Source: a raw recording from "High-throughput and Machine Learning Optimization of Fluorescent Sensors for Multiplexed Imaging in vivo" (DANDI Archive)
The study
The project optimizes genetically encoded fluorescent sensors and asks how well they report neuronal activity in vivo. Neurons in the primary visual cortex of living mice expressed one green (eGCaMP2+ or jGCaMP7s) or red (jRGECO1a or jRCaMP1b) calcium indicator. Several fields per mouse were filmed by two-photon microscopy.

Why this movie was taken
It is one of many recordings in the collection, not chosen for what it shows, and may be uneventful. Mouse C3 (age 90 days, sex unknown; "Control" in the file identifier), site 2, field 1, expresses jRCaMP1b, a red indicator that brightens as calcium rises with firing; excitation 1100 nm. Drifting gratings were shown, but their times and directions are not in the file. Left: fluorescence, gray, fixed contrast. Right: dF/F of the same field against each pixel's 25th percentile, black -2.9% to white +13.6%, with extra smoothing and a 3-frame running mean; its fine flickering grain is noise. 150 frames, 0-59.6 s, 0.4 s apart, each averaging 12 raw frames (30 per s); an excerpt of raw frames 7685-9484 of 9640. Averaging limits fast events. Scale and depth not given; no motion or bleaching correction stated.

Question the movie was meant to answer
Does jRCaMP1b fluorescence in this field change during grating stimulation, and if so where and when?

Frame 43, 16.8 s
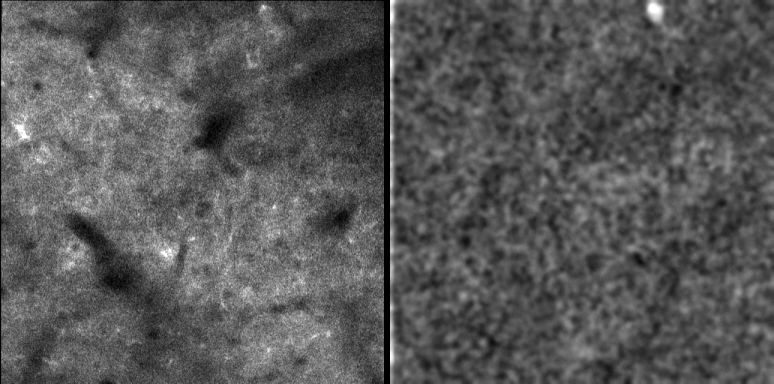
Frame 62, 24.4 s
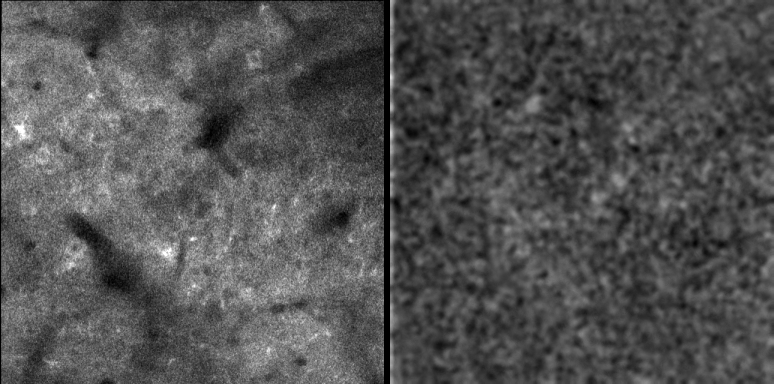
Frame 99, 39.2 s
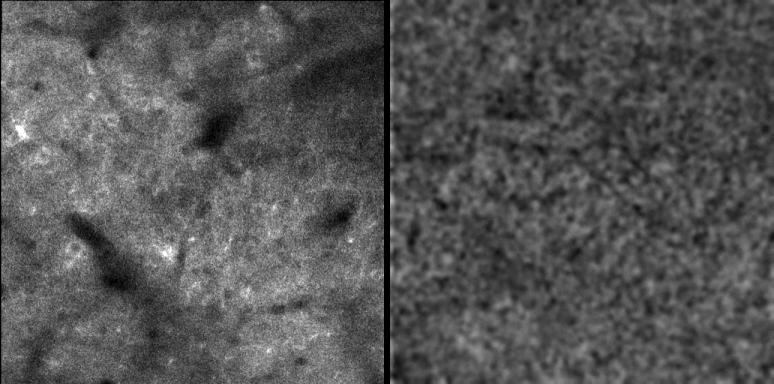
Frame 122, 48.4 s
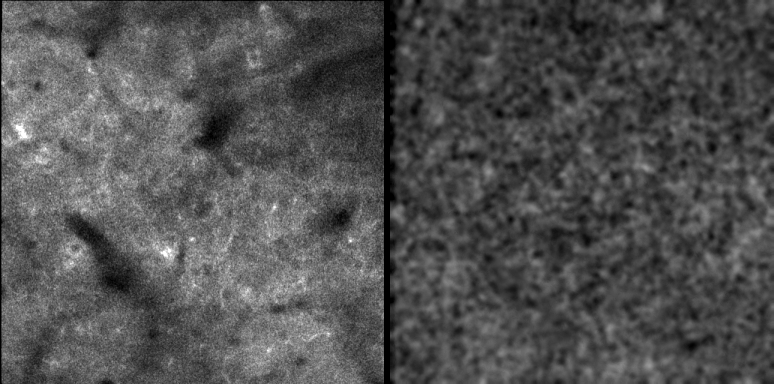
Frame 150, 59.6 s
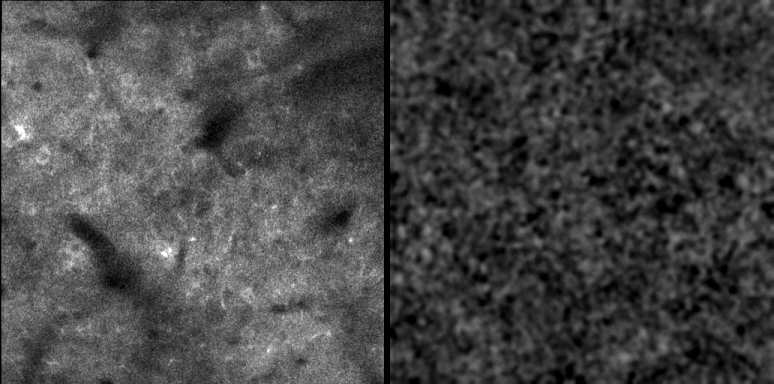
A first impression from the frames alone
Active ensembles recur after four waves (32 s) and not after one, two or three. Seen: the ring and upper-edge cells are hot at 13.6-15.2 s and again at 45.6 s. The dim upper soma and the site below the central bright cell are hot at 22.0 s and again at 54.4 s. The two sets barely mix. Inference: raw frame 7685 at 30 Hz is about 256 s, or 32 cycles of 8 s. If the published 8-direction, 8 s protocol ran from the start, the excerpt opens a fifth block and shows seven different directions. A match four waves apart would then be opposite directions of one orientation, so tuning could be read from one block without a stimulus log. Each pair is seen only once here, and the direction order is a guess.

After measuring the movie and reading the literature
Same neurons tend to answer every fourth grating
In one mouse's visual cortex, neurons lit by one visual stimulus tend to light again four stimuli (32 s) later, as expected if the stimuli follow a fixed order that returns to the same orientation every four steps.

First, what could not be done and what went against it. There is no stimulus log, and no excerpt reaches 64 s, so whether two matching waves are opposite directions or the same grating is untested. The reader's own movie is weak: one of the four cells, the ring soma, responds most in wave 35, between its responses in 33 and 37. Leaving out the four named cells removes the lag-4 pattern correlation (0.04, p = 0.42). Two recordings of another mouse, C01, show nothing.

Neurons in mouse V1 prefer edges of one orientation, and many answer that edge drifting either way. If gratings step through eight directions in order, such cells should light twice per round, four stimuli apart.

Three of the four cells do this. The upper-edge cell responds in waves 33 and 37 only (16.5, 9.2% dF/F). The upper soma (12.2, 8.4%) and the lower site (8.8, 15.8%) respond in 34 and 38. Random sites exceed 6.3% in 1% of cases.

The case rests on the other movies. Over four recordings of C3, the second-best wave is the lag-4 one in 64 of 109 eligible sites, 17.4 expected, at p = 0.00025 whatever detection threshold is used. The three recordings other than this one suffice (pooled p = 0.0002). One of them, movie 80, is the weakest: lag 1 is as common as lag 4 and the effect fades at high threshold. Blank periods show none. In C01 the count is 24 of 119, 19.8 expected.

The timing guess holds for C3. From raw frame 0, 4 of 4 recordings peak 6.0-6.8 s into an 8 s cycle. In 2 of 2 pairs of recordings over one patch, maps match when wave numbers agree modulo four, at every smoothing tried (p 0.0073 or less). A shuffled order or spontaneous rhythm would not do this. Nor would averaging 0.4 s of raw frames, or the display filter, which I bypassed. Excerpting does limit the test to three or four wave pairs per movie.

The cause is inferred. Dana et al. (PMC4846379) used 4 s blank, 4 s grating, eight directions and 320 s; these files last 321 s. Four stimuli shown ten times would look alike.

The biology is known: orientation tuning with these sensors (PMC4846379) and poor separation of opposite directions under isoflurane (PMC4338011). No dataset paper was found. What is left is practical and limited to one mouse: relative orientation tuning might be read from C3's public files without the log. Folding the full recordings at 64 s would settle it.

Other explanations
1. Four stimuli shown ten times, so lag 4 is the same stimulus: about 12%, not testable here. For: between recordings lag 0 and lag 4 match about equally in one pair (0.073, 0.090) and favour lag 0 in the other (0.063, 0.013) (6-7 wave pairs each). Against: the published protocol has eight directions; partner responses are weaker (median ratio 0.20-0.36), but picking the best wave biases that.
2. Chance or selection of cells: likely enough for this movie alone (p = 0.42 without the named cells); about 3% for C3 as a whole, given three other movies.
3. Spontaneous or arousal rhythm near 32 s: about 2%. Different sites recur in different waves, blanks show nothing and separate recordings align modulo 4.
4. Motion, vessels, or making of the clip: about 2%. Shifts 0.05 px or less (main movie), vessels masked. The unfiltered left panel was measured, not the smoothed dF/F panel. Averaging 12 raw frames (0.4 s) cannot create a 32 s cell-specific recurrence; frame-difference spectra show no period of 80 frames (resolution limited to 149 intervals); C01 clips, made the same way in the left panel, show none. Excerpting matters: it leaves three or four wave pairs per movie and hides lag 8.
5. Shuffled order: contradicted for C3 by (e); open for C01, along with stronger direction selectivity (partner/best 0.02-0.03) and activity unrelated to the gratings.

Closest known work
PMC4846379 (opened, passages), Dana et al. 2016: nearest. Same: jRCaMP1b and jRGECO1a in mouse V1, 4 s blank + 4 s grating, eight directions, five trials each, 320 s; orientation-tuned responses stable over trials (Fig. 3b, by caption). Differs: stimulus times known, trials averaged; the passages read do not state the order. Left as new: only that four C3 recordings of this dataset appear locked to frame 0 with an order of period four.
PMC4338011 (opened, passages), Goltstein et al. 2015. Same: V1 ensembles tell opposite directions apart poorly under isoflurane (0.18 bits at 180 degrees, 0.64 at 90). Differs: synthetic dye, known stimuli; anaesthesia state here is unknown.
PMC7092962 (not opened, abstract): depth changes V1 selectivity.
PMC8397766 (not opened, abstract): grating responses stable over sessions.

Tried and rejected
- First detector, vessels kept, pre-wave subtraction: main movie p = 0.16; three other C3 movies p = 0.009-0.019. Replaced in all movies because it picked vessel edges; this choice favours the main-movie result.
- Nine hand-picked sites: lag 4 only +0.17.
- Main movie without the reader's cells: excess 0.04, p = 0.42.
- Whole-field maps within movies: lag 4 is -0.178, 0.027, -0.222, 0.007 (main, 85, 80, 83); a peak only in 85 and, barely, 83.
- C01 recordings matched across depth: registration r only 0.226, no match at modulo 4, so a weak negative.
- Different-site recording pairs: patches do not register.
- 64 s fold: impossible.

